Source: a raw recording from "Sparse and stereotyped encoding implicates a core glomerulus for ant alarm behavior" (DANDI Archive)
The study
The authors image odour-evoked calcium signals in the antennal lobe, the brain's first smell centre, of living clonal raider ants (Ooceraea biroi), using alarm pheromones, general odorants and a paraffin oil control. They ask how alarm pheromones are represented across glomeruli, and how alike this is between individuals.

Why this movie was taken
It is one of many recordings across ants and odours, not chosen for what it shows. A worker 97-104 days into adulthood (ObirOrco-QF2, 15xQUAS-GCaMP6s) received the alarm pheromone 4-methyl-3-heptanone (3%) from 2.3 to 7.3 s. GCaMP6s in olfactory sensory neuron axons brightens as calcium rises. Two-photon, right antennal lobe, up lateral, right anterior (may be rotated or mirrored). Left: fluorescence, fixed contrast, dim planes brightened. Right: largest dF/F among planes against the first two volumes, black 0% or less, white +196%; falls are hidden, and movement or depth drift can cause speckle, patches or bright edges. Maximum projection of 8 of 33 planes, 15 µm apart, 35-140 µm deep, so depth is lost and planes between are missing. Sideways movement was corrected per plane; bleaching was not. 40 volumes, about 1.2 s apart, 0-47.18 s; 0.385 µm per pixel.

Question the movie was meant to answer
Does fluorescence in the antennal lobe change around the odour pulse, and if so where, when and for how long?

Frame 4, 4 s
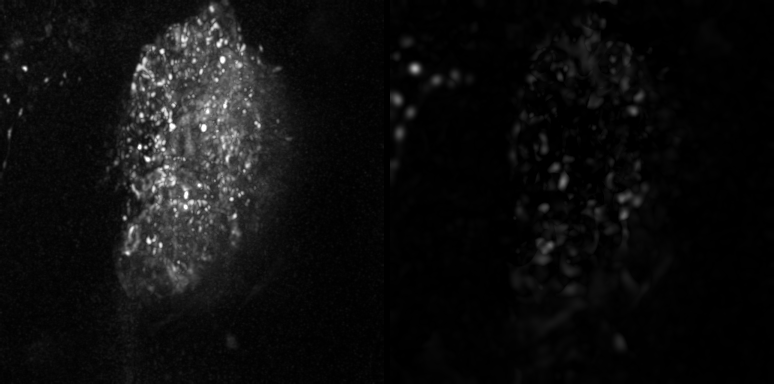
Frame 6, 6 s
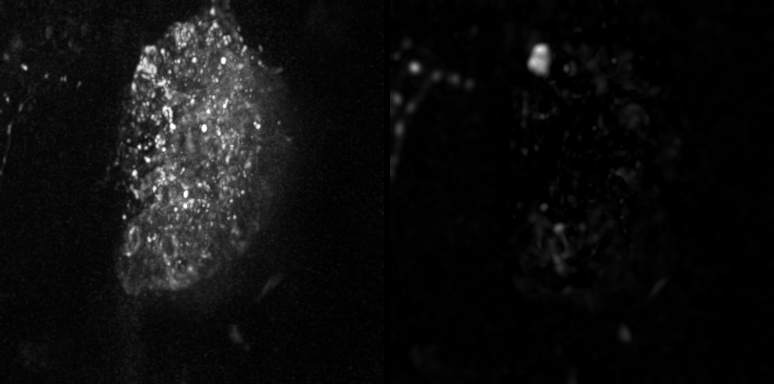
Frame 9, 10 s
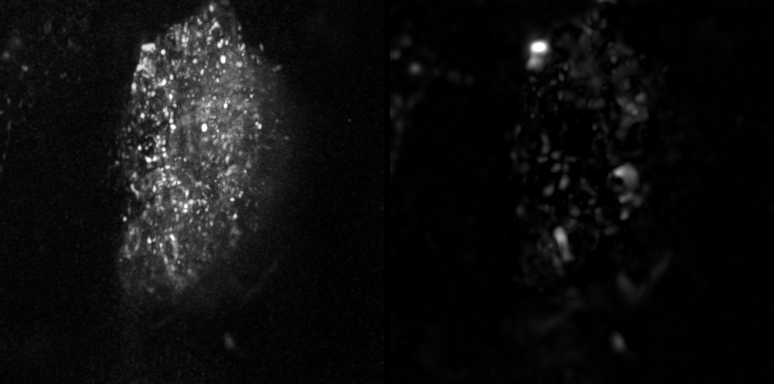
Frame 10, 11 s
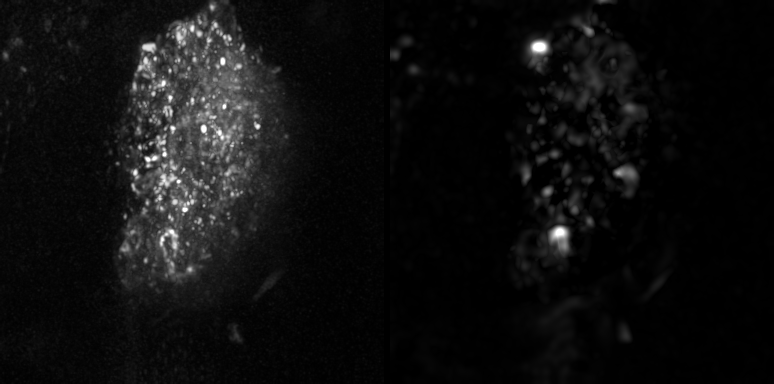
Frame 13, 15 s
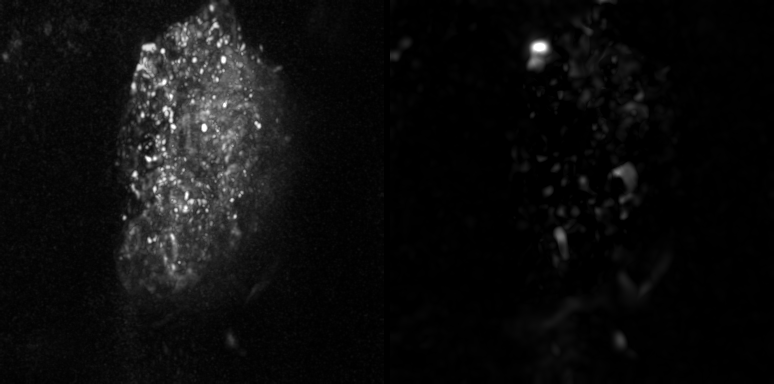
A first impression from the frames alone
Labelled varicose neurite outside the lobe responds before any glomerulus. Seen: beads along two rows light together at 4 s, before the lobe response at 5 s, keep their pattern and fade smoothly over about ten seconds. The notes report the same beads after onset in two other recordings of this ant, once with another pheromone. Inferred: one branching neurite responding to several odours or to the airflow change. If so, Orco-QF2 labels a cell beyond the sensory axons of the lobe, or labelled axons take an unexpected route. The identity is unknown.

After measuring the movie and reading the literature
Odour pulse lights beaded nerve outside ant's smell centre
In all three recordings opened from one ant, a string of labelled nerve beads lying outside the brain's smell centre lit up within about three seconds of an alarm-pheromone pulse and faded in about ten, but what the cell is, and whether smell or moving air drove it, is untested.

What these movies cannot say comes first. There is no vehicle trial, no depth stack and no stain, so driver, route and cell are untested; and the claim that the beads respond before any glomerulus came out unsupported.

What is seen is strong for one animal. The reporter is meant to mark olfactory sensory axons ending in the lobe, yet across dark tissue outside it two rows of beads, partly joined by a thin fibre, switch on after the pulse starts. Seven of seven measured beads go from almost nothing to near peak between volumes 3 and 4, then fade with a decay of about 3 s. A blind count finds ten new spots at frame 4, one at frame 5 and none later. The beads appear in 3 of 3 recordings of this ant, two with 4-methyl-3-heptanone and one with 6-methyl-5-hepten-2-one; templates built from each recording match the other two in 6 of 6 pairings (0.38-0.58, controls 0.21 or less). In three other ants the layout is found in none. One of the three has different spots rising at onset, one a late cluster, one nothing.

Could the processing have made it? The maximum projection of eight planes loses depth, may put separate cells on one sheet and could show a fibre entering focus. The dF/F panel exaggerates dim pixels, but the beads are plain in the fluorescence panel. No averaging over time was used. In main the lobe is steady at onset and later drift never restores the beads. In rec_15996852 lobe-wide change from frame 3 and a dip in a resting fibre leave some room for a focus change in that trial.

Timing is weaker. The beads precede the top glomerulus by one volume in main, but planes are scanned in turn and bead depth is unknown. In rec_15997050 a lobe site rises in the same frame, and in another ant lobe patches rise before the outside spots. The beads do fade faster than the top glomerulus in main, which stays bright to the end.

Labelled Orco-line fibres outside the lobe are known: the nearest paper opened, PMC13692247, shows mouthpart axons running through the subesophageal ganglion towards the deutocerebrum, and off-target cells, in ant larvae. Left as new is a pulse-timed response in such a neurite in an adult. The source paper was not readable. Its companion averages frames 1-5 as baseline, which would hide this signal if the source did the same.

Next: this ant's paraffin-oil trials and the full 33-plane stack, if the archive holds them.

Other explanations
1. Depth shift or movement (about 5%). For: only lateral motion was corrected; bead positions jitter about 5 px in some frames; rec_15996852 has lobe-wide change from frame 3, and its resting beaded fibre dips near onset (114, 114, 87, 60 at one bead), which a small focus change could give. Against: in main the lobe is stable at onset, the static features stay, the beads fade over several frames and never return with larger drift.
2. Air-flow or valve change as the driver (about 35%). For: same beads with two odours; no vehicle movie. Against, weakly: peak size differs between trials (78, 51, 111). Paraffin oil gave a steady signal in the companion study, but not measured here.
3. Arousal- or behaviour-linked modulatory cell (about 20%, overlapping with the leaky-cell identity). For: varicose form, brief onset response. Open: no stain or behaviour record. In rec_16002495 new spots appear at frames 7-9, again at 18 and singly later, which fits spontaneous activity or drift.
4. Chance spontaneous event (under 2%): onset volley in 3 of 3 trials and no later volley.
5. Responds before any glomerulus (about 15% as a true lead). For: one volume ahead of the top glomerulus in main and roughly so in rec_15996852 and rec_16000581. Against: unknown scan depth; rec_15997050 lobe site in the same frame; rec_16000581 lobe patches rising at frames 3-4 before the outside spots at frame 5.

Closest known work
Nearest opened: PMC13692247, a previously generated Orco-promoter GCaMP6s ant line in larvae, apparently this one (inference). Same: labelled mouthpart neurons project to the subesophageal ganglion and on to the deutocerebrum, and some off-target cells are labelled. Differs: larvae, anatomy only. Left as new: a pulse-timed calcium response in a labelled neurite outside the lobe of an adult ant, seen in one animal.
PMC5063964 (opened): Anopheles Orco axons from the labella reach the subesophageal zone. Mosquito, anatomy.
PMC11917485 (opened): Aedes orco-QF2 axons in the subesophageal zone, and spurious brain labelling from 3xP3 markers. Mosquito; the ant line carries ie1-DsRed, not known to do this.
PMC11265976 (opened in passages): same line in younger adults, lobe only.
PMC13733831 (opened, abstract only): pupal spontaneous activity in olfactory neurons.
PMC5660842 (not opened, abstract): varicose tyraminergic fibres in bee brain; shape only.

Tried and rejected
My earlier statement that the beads respond in rec_15997050 without lobe activity is withdrawn as too wide: the top glomerulus is silent there, but site (61,199) rises with the beads.
Same layout in other ants: rejected. rec_16000581 0.12-0.13, rec_16002495 0.21-0.27 with late-window nulls of 0.25-0.28, rec_16004640 0.10-0.13. The main movie scored with its own template (0.84-0.92) is circular and is not used.
Bead correlation in rec_16000581 failed on left-panel maxima among static spots (0.08); right-panel traces at fixed points show five spots rising together at frame 5, the blind count finds three, and late local maxima there reach 0.45-0.81 of peak, so that case is only suggestive.
Late-window maxima in the same ant reach 0.28 of peak in rec_15997050 and 0.25 in rec_15996852. Isolated single new spots occur there at frames 10, and 14 and 19.
General brightening rejected: background 10-18 throughout, low-left area 0 bright pixels in main, resting fibre does not rise. Depth assignment from the projection was not possible. Searches on aminergic cells and ant tracts gave no direct match.

